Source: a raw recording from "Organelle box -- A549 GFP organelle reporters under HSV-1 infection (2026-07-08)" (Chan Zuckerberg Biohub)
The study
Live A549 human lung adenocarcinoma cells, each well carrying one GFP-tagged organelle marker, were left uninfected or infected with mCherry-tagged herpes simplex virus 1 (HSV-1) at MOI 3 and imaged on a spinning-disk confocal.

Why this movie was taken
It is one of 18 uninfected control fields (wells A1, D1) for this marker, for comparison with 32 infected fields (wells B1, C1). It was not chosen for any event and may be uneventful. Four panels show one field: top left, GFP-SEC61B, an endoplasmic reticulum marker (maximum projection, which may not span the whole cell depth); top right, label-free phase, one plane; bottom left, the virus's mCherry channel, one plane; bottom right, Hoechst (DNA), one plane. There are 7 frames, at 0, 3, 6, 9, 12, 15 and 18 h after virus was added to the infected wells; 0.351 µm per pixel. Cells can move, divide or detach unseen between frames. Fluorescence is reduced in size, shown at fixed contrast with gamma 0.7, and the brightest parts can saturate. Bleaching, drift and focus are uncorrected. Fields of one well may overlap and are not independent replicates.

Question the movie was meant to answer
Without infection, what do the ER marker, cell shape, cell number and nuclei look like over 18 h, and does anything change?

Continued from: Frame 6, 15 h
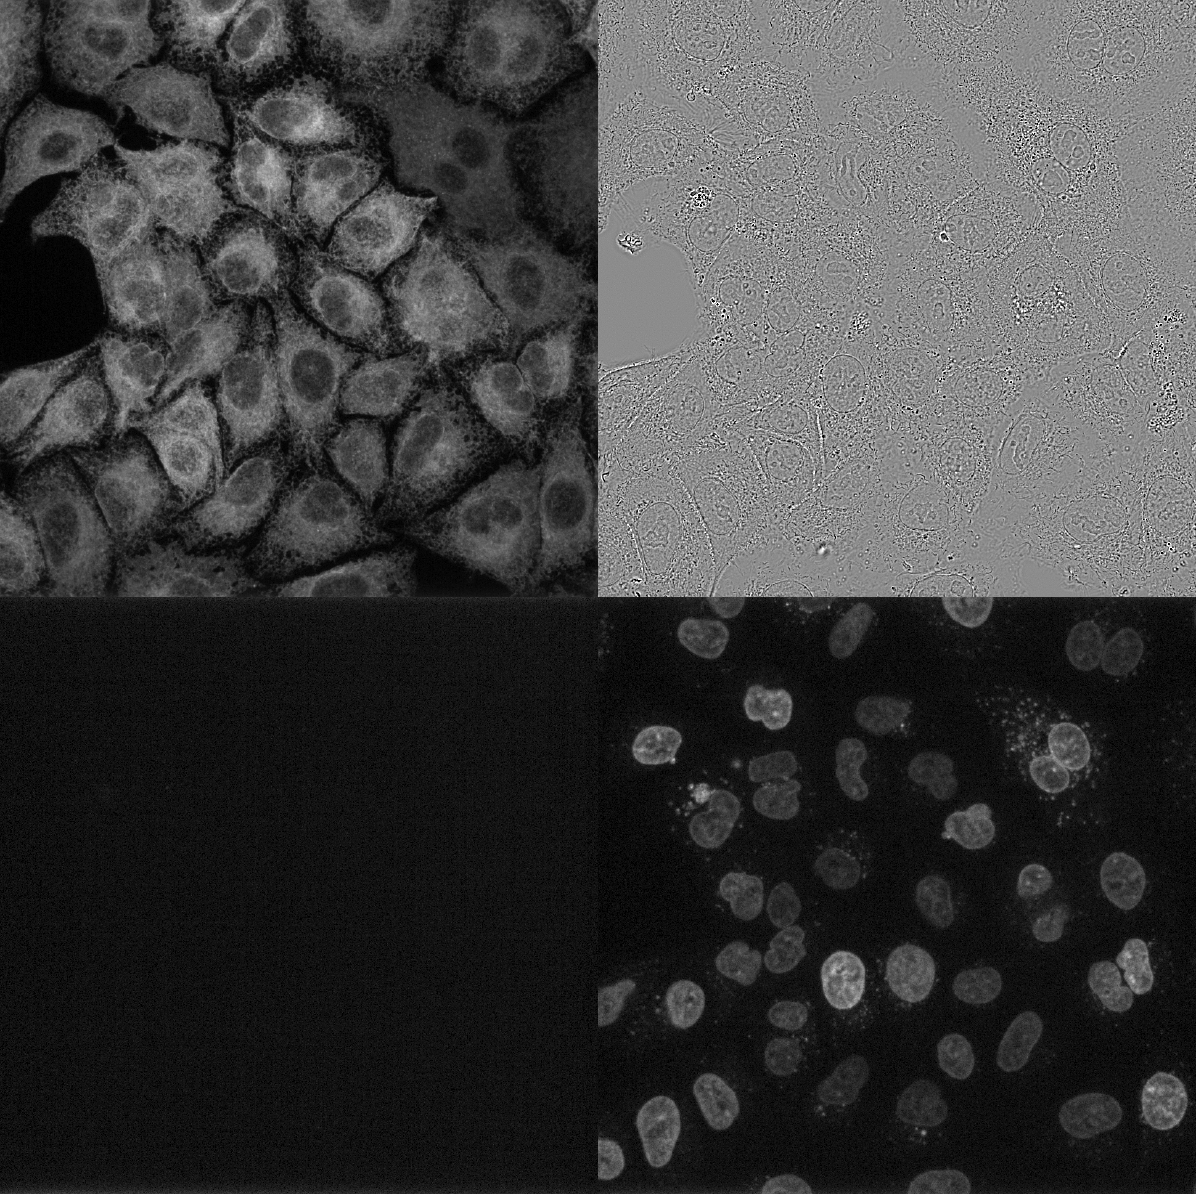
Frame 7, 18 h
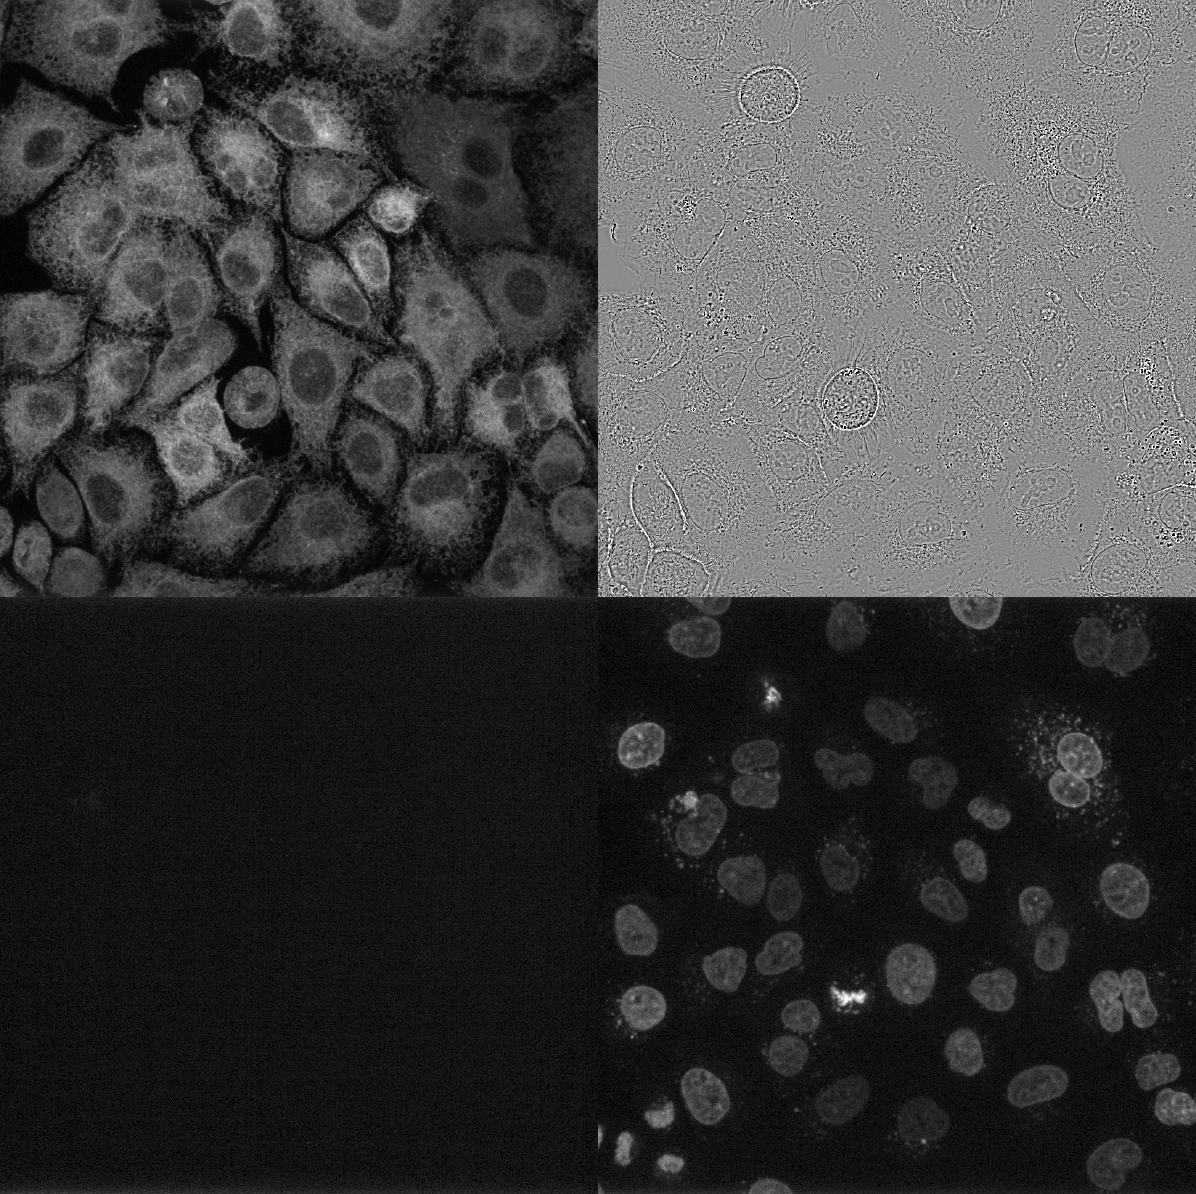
Mitosis dominates this interval, and two cells are caught in it. Near the top, the cell with the lobed nucleus, and near the centre, the cell with the large bright nucleus, have rounded up, leaving radiating retraction fibres. Their DNA is condensed, plate-like in the central cell, so prometaphase or metaphase is likely. Their dark nuclear outlines are gone and ER membrane surrounds the chromosome region, as expected after envelope breakdown. A lobed nucleus thus does not prevent mitotic entry.

At the lower left corner, two cells have become four compact ones with condensed DNA, probably in telophase. Two more divisions are inferred, beside the giant and at the right edge. Several of these mothers had bright nuclei at 15 h, consistent with replicated DNA.

The trio cell keeps its intact nucleus and Hoechst clumps as it spreads, weakening the case for dying material; the left gap is almost closed. The giant stays binucleate, interphase ER remains lacy, and virus signal is at background. Over 18 h, uninfected cells proliferate and crowd without ER collapse.

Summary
A549 cells grow as a motile epithelial island whose ER, marked by GFP-SEC61B, runs from the nuclear envelope out to the cell edges. Cells spread, rearrange and advance into open substrate, which falls from about a fifth of the field to a few percent by 18 h. They also proliferate: about 14 divisions are seen or inferred from 6 h on. Most mitoses fell between frames, but a probable telophase pair at 12 h returned to interphase by 15 h. At 18 h four compact cells were probably in telophase, and two more cells had rounded up in probable prometaphase or metaphase. The ER is partitioned at each division: it surrounds the chromosome region after envelope breakdown, rims the re-formed daughter nuclei, and spreads again as daughters flatten. Some divisions look irregular: one binucleate cell probably divided three ways between 6 and 9 h, and several normal-looking mothers gave daughters with lobed nuclei. A giant binucleate cell never divided. Virus signal stayed at background throughout.

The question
Without infection, interphase ER stays dense around nuclei and lacy at the margins from 0 to 18 h, with no collapse or fragmentation. What changes is cell number, shape and crowding: nuclei in the field rise from about 39 to 49 by eye, partly through migration. Another field of this well and one of well A1 also gained nuclei and filled their gaps. Rounding, loss of the nuclear outline and bright condensed DNA all occur here in mitosis (18 h), so none alone can be read as infection; nor can binucleate or lobed nuclei, present from 0 h. In one infected field compared, the difference was collective: most cells rounded, open substrate grew, Hoechst retreated to the nuclear rim and virus signal rose from 9 h on. I saw no convincing death here. The movie answers clearly for this field (0, 9 and 18 h show it best), but only partly for the condition, at 3 h steps and with DNA in one plane.

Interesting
1. One binucleate cell (6 h) became three small cells (9 h), two of whose nuclei later shared one ER outline with no seam (12 to 18 h). A second case may be the two compact cells beyond the giant at 0 h, which became one two-nucleus territory by 3 h and stayed so. Furrow regression could thus make binucleate cells during the movie, after a tripolar mitosis in the first case. Moderate confidence, since overlapping cells could mimic it. Test: 5-minute imaging with centrosome and membrane markers, then chromosome counting by FISH.

2. Lobed nuclei formed during the movie: a large round nucleus (12 h) gave two bilobed daughter nuclei (15, 18 h), and nearly round nuclei gave notched ones in the left cluster (9 h). Two multilobed nuclei near the centre at 0 h were somewhat smoother by 9 h, though one bent again at 12 h, and both cells divided. Lobes may be set as the envelope closes around spread chromosomes and relax as the nucleus grows; actomyosin contractility also deforms cancer-cell nuclei (PMC5527285). Moderate confidence that lobes arise at mitotic exit, low for the mechanism, because one plane can cut a tilted nucleus into pieces. Test: z-stacks with a lamin marker through mitosis, with and without myosin inhibition.

3. The giant binucleate cell stayed undivided for 18 h, with Hoechst-positive specks around its nuclei. It could be polyploid and arrested or senescent, with dye in lysosomes. The lack of division in the movie is clear; arrest is a guess. Test: a FUCCI cell-cycle reporter over several days, p21 and senescence-associated β-galactosidase staining, and a lysosome dye.

